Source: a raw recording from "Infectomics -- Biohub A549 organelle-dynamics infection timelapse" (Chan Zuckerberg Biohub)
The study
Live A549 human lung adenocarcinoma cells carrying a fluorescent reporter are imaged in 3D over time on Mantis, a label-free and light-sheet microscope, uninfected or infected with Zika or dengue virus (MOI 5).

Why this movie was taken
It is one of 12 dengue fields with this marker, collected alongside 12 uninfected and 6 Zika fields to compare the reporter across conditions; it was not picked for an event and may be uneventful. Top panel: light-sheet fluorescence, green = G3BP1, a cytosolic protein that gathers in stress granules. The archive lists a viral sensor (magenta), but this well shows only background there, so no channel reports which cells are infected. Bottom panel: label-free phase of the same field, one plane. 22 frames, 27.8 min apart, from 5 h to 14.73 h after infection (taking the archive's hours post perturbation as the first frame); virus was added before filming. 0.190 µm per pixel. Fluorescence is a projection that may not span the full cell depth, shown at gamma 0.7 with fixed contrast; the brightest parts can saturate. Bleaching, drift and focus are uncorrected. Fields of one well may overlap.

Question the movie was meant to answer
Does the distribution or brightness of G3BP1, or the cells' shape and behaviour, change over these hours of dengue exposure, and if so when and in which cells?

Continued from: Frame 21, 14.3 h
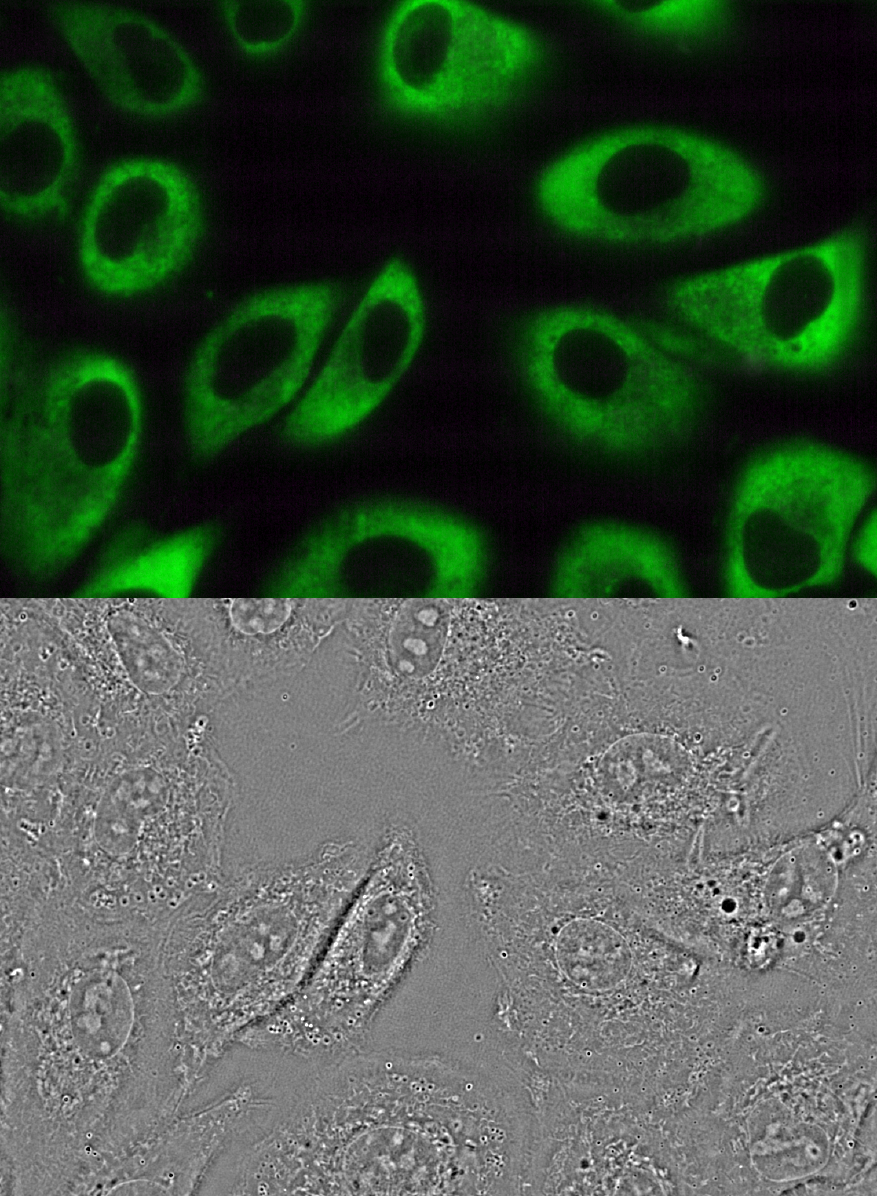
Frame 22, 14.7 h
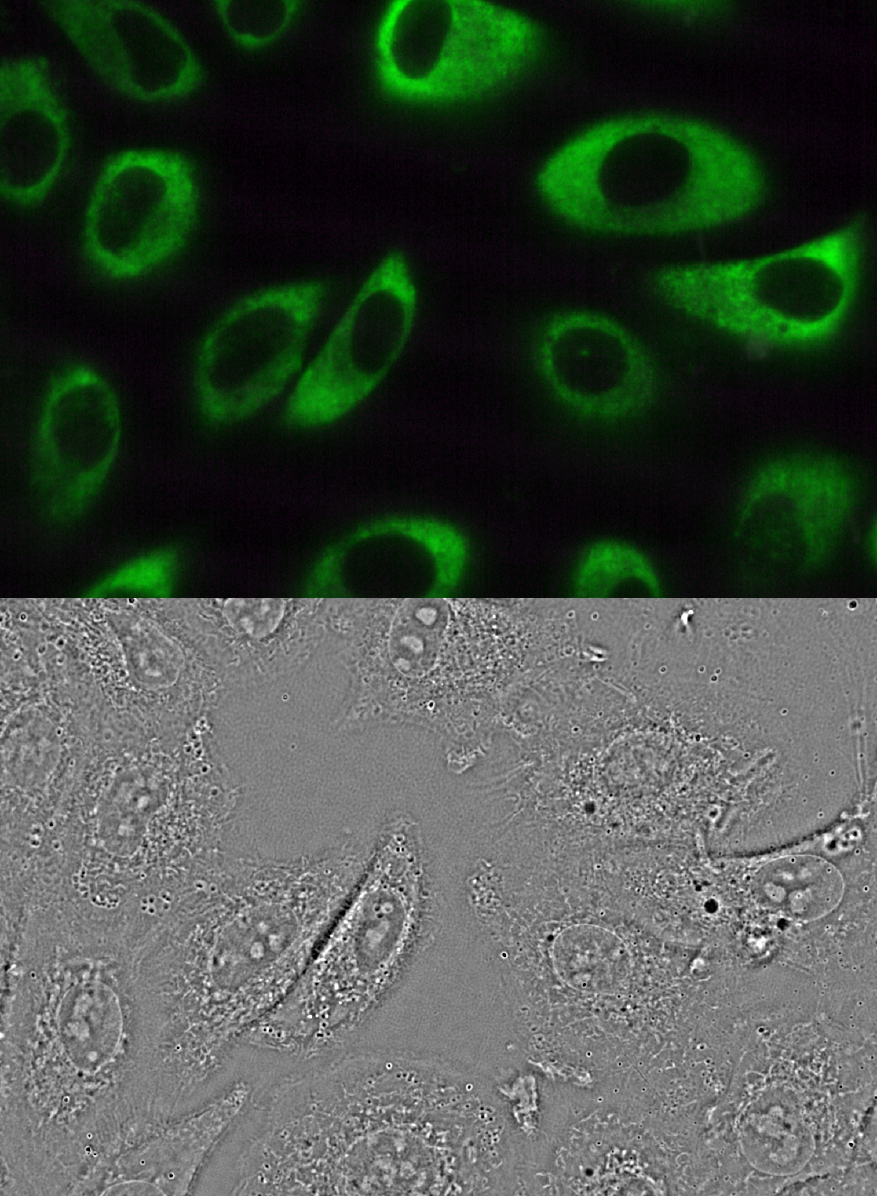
The cells probably did not lose G3BP1 or contract together at 14.7 h. G3BP1 dims and its outlines shrink sharply in the recovered, lower-left and lower-right cells, yet phase shows all three still broadly spread with intact nuclei, so the light sheet most likely sampled a higher slice. G3BP1 haze over the lower-right nucleus fits cytoplasm lying above it. The lower-left cell's G3BP1 no longer reaches the field edge, again without a matching change in phase.

The right-edge cell does change in phase: its upper margin becomes a taut concave arc between adhesions, and its nucleus becomes a smoother, wider oval, the dent largely gone. Actomyosin tension probably reshapes both. G3BP1 in its front is mottled between vesicles, without distinct granules.

The recovered cell's nuclear outline contains one G3BP1 speck that has kept nearly the same place in the nucleus since 5.0 h, before, during and after the granule pulse. It is therefore probably a stable structure, such as cytoplasm held in a fold of the envelope or a small nuclear body, and not a second pulse. Over the movie, G3BP1 stayed mostly diffuse, with one clear, transient granule response at about 11.5–12.9 h; its link to dengue is unproven.

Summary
G3BP1 stays dispersed in the cytosol while mRNA is being translated. When initiation stalls, it condenses with released mRNA into stress granules. From 5.0 to 11.0 h these A549 cells crawled and reshaped their edges, and in interphase kept G3BP1 diffuse and out of their nuclei. Two upper-left neighbours rounded by 7.8 h, when G3BP1 spread through the whole body. They divided by 8.2 h, and their daughters soon excluded G3BP1 from re-formed nuclei. A lower-right cell rounded at 11.0 h and divided by 11.5 h, when a narrow neck joined it to a sister at the field edge.

The cell right of centre, triangular at the start, formed G3BP1 foci at 11.5 h. They peaked at 12.4 h, weakened by 12.9 h and were essentially gone at 13.3 h, fitting brief translational arrest and recovery, although translation was not measured. The right-edge cell migrated inward, met the granular remnant at 10.6 h and then moved with it. Dimming at 14.7 h probably reflects a higher sampled slice, because phase shows the affected cells still spread.

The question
The movie answers this partly. G3BP1 distribution clearly changed in one interphase cell, right of centre, at 11.5–12.9 h, and had recovered by 13.3 h. It also changed in the dividing cells at 7.8 and 11.0 h, but there mitosis explains it. Shape and behaviour changed through migration, rounding and respreading, with no death wave or shared loss of adhesion; the 7.8, 10.6 and 13.3 h frames show this.

No convincing brightness change emerged, since bleaching and sampled depth confound it: neighbours brightened together at 12.9 h and many dimmed at 14.7 h. Two other dengue fields of this well also contained cells with many G3BP1 foci from about 12.4 h on, while two uninfected fields showed no comparable response. That makes a link to dengue more plausible, but the uninfected cells came from another well and had brighter reporter. Without an infection marker, no change here can be assigned to the virus, and missing granules could mean either viral restraint, as reported for dengue (PMC5225315), or no infection.

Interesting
The granule response was a single pulse in one cell, which had carried a lone perinuclear G3BP1 punctum at 5.0 h. It could mark a cell passing a PKR threshold, or small RNase L-dependent bodies (PMC7008361), though nothing here separates them. A different, faint speck inside its nuclear outline persisted all movie, so it does not track the pulse. I am fairly sure of the pulse and unsure of its cause. Faster volumetric imaging, then dsRNA, NS3, phospho-eIF2α and poly(A) staining of the same cell, with PKR and RNase L knockouts, would test this.

Two neighbours entered mitosis almost together. They may be sisters, though their different reporter levels, each passed to the daughters, weakly argue against it. Coincidence is plausible. Longer lineage tracking with a cell-cycle reporter, across infected and uninfected fields, would test synchrony and any effect of dengue.

The granular remnant lay still until the right-edge cell reached it, then moved about 14 µm along that cell between 12.4 and 13.3 h. It probably stuck to the cell's surface and was dragged, and could be on its way to being engulfed. The cell's dark vacuoles were there before contact, so they do not show uptake, and the nuclear hollow seen at 14.3 h held G3BP1-rich cytoplasm and no vacuole. My confidence in engulfment is low. Membrane and LAMP1 markers in full 3D would test it.

